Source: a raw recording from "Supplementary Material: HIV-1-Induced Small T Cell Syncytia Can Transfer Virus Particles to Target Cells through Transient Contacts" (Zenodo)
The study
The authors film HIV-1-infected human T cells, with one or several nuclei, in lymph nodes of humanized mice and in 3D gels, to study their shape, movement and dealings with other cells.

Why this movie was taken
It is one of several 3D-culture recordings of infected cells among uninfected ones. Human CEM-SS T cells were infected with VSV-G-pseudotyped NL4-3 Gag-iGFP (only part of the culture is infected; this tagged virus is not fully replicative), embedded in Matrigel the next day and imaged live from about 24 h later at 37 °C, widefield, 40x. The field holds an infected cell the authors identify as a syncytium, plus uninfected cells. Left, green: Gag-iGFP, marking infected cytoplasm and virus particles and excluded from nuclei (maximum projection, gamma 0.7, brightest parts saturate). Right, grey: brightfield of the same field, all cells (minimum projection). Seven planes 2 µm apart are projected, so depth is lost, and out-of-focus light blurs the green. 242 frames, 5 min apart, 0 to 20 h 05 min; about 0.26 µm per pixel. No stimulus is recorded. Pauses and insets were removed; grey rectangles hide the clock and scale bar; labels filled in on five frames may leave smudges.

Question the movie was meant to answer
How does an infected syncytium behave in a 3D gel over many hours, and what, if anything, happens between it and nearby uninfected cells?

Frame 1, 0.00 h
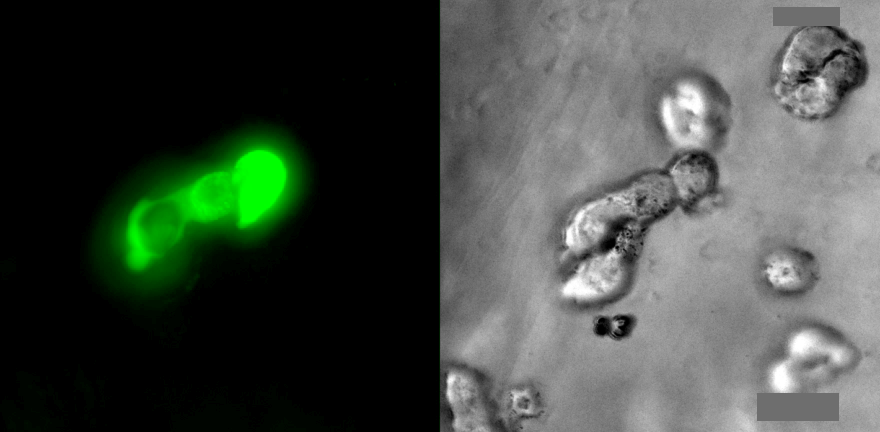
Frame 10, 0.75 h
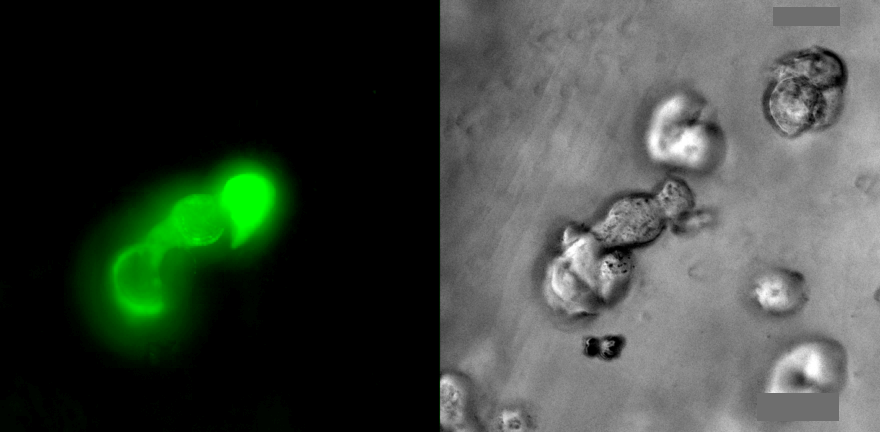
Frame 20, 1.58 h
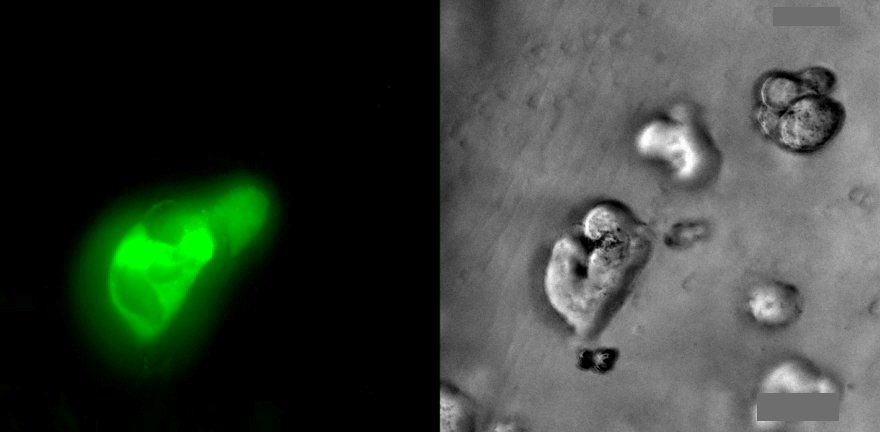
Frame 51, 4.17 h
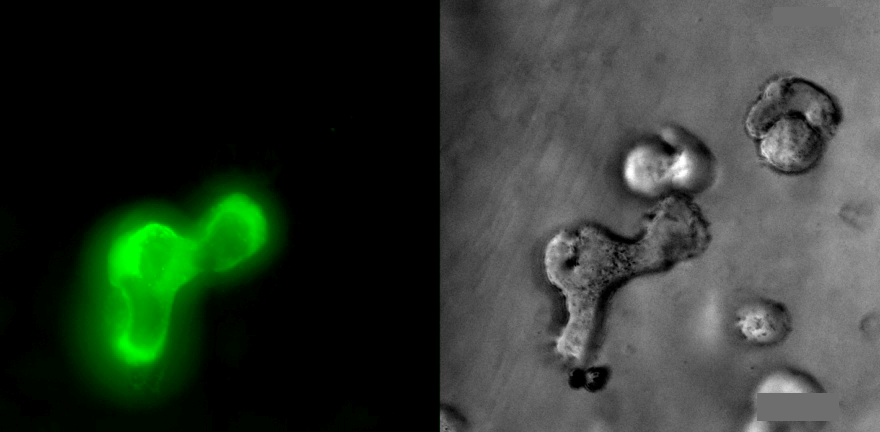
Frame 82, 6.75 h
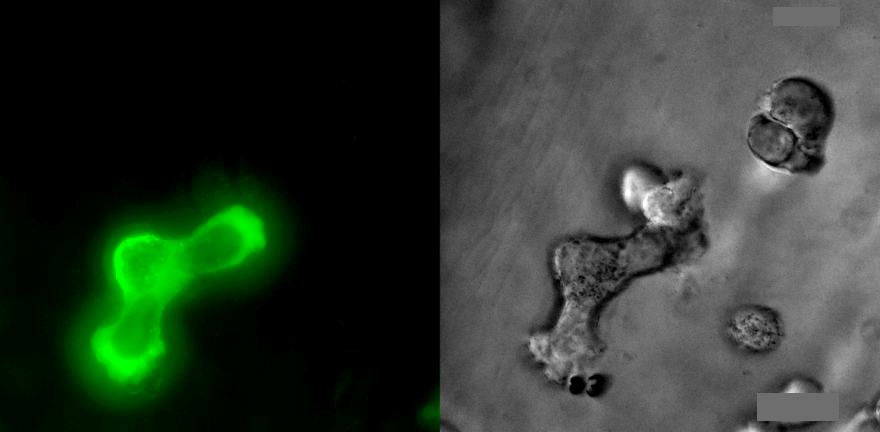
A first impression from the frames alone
The initial body may be two or more infected cells with different Gag loads that merge around 1.6-2.8 h. Seen: for the first hour a saturated lobe meets a much dimmer body at a sharp, nearly straight border. The saturated material then lies as a sharp-edged band inside the body (1.58-1.67 h), then as a brighter half (2.25 h), and Gag is nearly even by 2.83 h. Known: unassembled cytosolic Gag should even out through open cytoplasm far faster than an hour. Inference: the long-lived border suggests a membrane between cells, and the later evening out suggests infected cells fusing with each other. Part of the syncytium would then be built in this movie rather than present at the start.

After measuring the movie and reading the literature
Bright lobe sits in a virus-filled gel pocket
In this one movie, the very bright end of the infected cell is best explained by a thick cytoplasmic lobe lying in a gel pocket full of shed virus, as the authors describe, and merging of two infected cells is neither needed nor fully excluded.

This is one body in one movie, and three wanted tests failed. True Gag levels are hidden by clipping; automated nucleus counting did not work; and filling of the uninfected cell could not be told from movement.

In the first hour the infected body ends in a lobe so bright that the display clips, beside a dimmer section. The first reader took this border for a membrane between two infected cells. The step is real (0.74 to 0.98 over about 1.6 um in frame 1), but its height is unknown.

The next frames suggest what the lobe was. From about 1.0 to 1.8 h the lobe seen in brightfield draws back, yet a green shape with the same straight edge and pointed tail remains in the gel. Overlap with the frame-1 lobe is 0.62-0.75 at the lowest threshold and 0.40-0.65 at the highest. Its brightness falls from 0.54 to 0.39 (frames 19-23), still well above empty gel. When the body pushes back in at frame 24 the place clips again. A late bright lobe left no such remnant at two sites checked. The authors describe a pocket of released virus that a lobe leaves and re-enters. That the remnant is virus is their reading; single puncta are not resolved here.

The bright 'band' at 1.6 h looks like cytoplasm between nuclei, which exclude Gag. It is not simply lobe contents spreading: a second bright patch appears in frame 19 about 18 um away while the lobe patch persists.

The caption says that the body has two nuclei and soon fuses with an uninfected cell. A cell lacking Gag is beside it from frame 1. Its disc rises from 0.65 to 1.01 of the body's level between frames 24 and 25, but 16% of control positions rise as much. This fits the caption without proving it.

The best control is later in the movie. The bottom lobe of the same syncytium is 1.67-1.97 times the median in 9 of 9 sampled frames from 9.25 to 11.25 h. It meets a dim nuclear zone at a step as steep as the early one in 4 of 4 frames. Such a border can therefore exist inside one cell body.

Against this reading, the early lobe is still clipped just outside the pocket in frames 17-18. Thickness, Gag gathered in a uropod-like end (known in T cells, PMC2965768) or adhering virus could explain it, and a second infected cell is not strictly excluded.

The border is better explained by the published virus pocket and by lobe thickness. Nothing here requires two infected cells to merge; unclipped stacks or photobleaching would settle it.

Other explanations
1) Two infected cells with unequal Gag that fuse at 1.6-2.8 h. For: sharp border, neck in brightfield, lobe still bright outside the pocket; the fill test could not show that the only fusion is with an uninfected cell. Against: the brightfield lobe shrinks to a small bead (clipped patch 8.3 um across in frame 17) with no nucleus visible, though clipping could hide one; equally steep steps later; second patch 18 um away; the caption's three nuclei leave no extra one. About 7%.
2) Gag concentrated in a uropod-like lobe, with no pocket contribution. For: lobe bright outside the pocket, and known in T cells (PMC2965768). Against: does not explain the stationary remnant. As sole cause about 5%; as contributor about 50%.
3) Purely optical (saturation, thickness, focus). For: early lobe pixels are all clipped; late lobes look alike. Against: the remnant is signal away from the cell. As sole cause about 6%; as contributor very likely.
4) The remnant is a detached fragment or bleb, not free virus. For: puncta are not resolved here, and later detached-looking green bodies are seen around the cell. Against: no matching body in brightfield; the authors report puncta. About 15% for the remnant's identity only; it does not imply fusion of infected cells.

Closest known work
Nearest: PMC4690882 (opened), the source. Same movie; it reports the free-virus pocket, the lobe leaving and returning, and fusion with an uninfected cell. Left as new: only the negative point that the sharp step is not evidence of a membrane, with its measurements.
PMC2965768 (opened in passages): Gag-YFP stays in T cell uropods for nearly 30 min. Same: a Gag-rich end persists in one cell. Differs: polarised cells and membrane Gag, not syncytia.
PMC5289631 (opened in passages): review of HIV syncytia; passages describe Env engaging receptors on neighbouring cells.
PMC6950393, PMC3970140, PMC5823155 (abstracts only): control or quantification of HIV cell-cell fusion; the abstracts do not describe infected cells with unequal Gag evening out.

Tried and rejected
Integrated Gag per compartment: lobe clipped throughout frames 1-6. p95/median as a measure of evening out: capped by clipping. Target-cell filling as proof of fusion: control positions rise as often (16-18%), and jittered disc ranges overlap for frames 20-21 (up to 0.90-0.98) with 25-28 (0.81-1.28), so it is downgraded. Automated nucleus count: failed, 0-2 found. Pocket as mere glare: empty gel reads 0.05-0.09 in frames 21-23; a second haze patch fell on the cell and was discarded. Searches for fusion between infected T cells found no direct match.
Processing: maximum projection, clipping and compression can exaggerate the border and merge depths, and could produce much of the step; they could not make signal stay at a gel position after the lobe leaves, though out-of-focus glare may add to it.

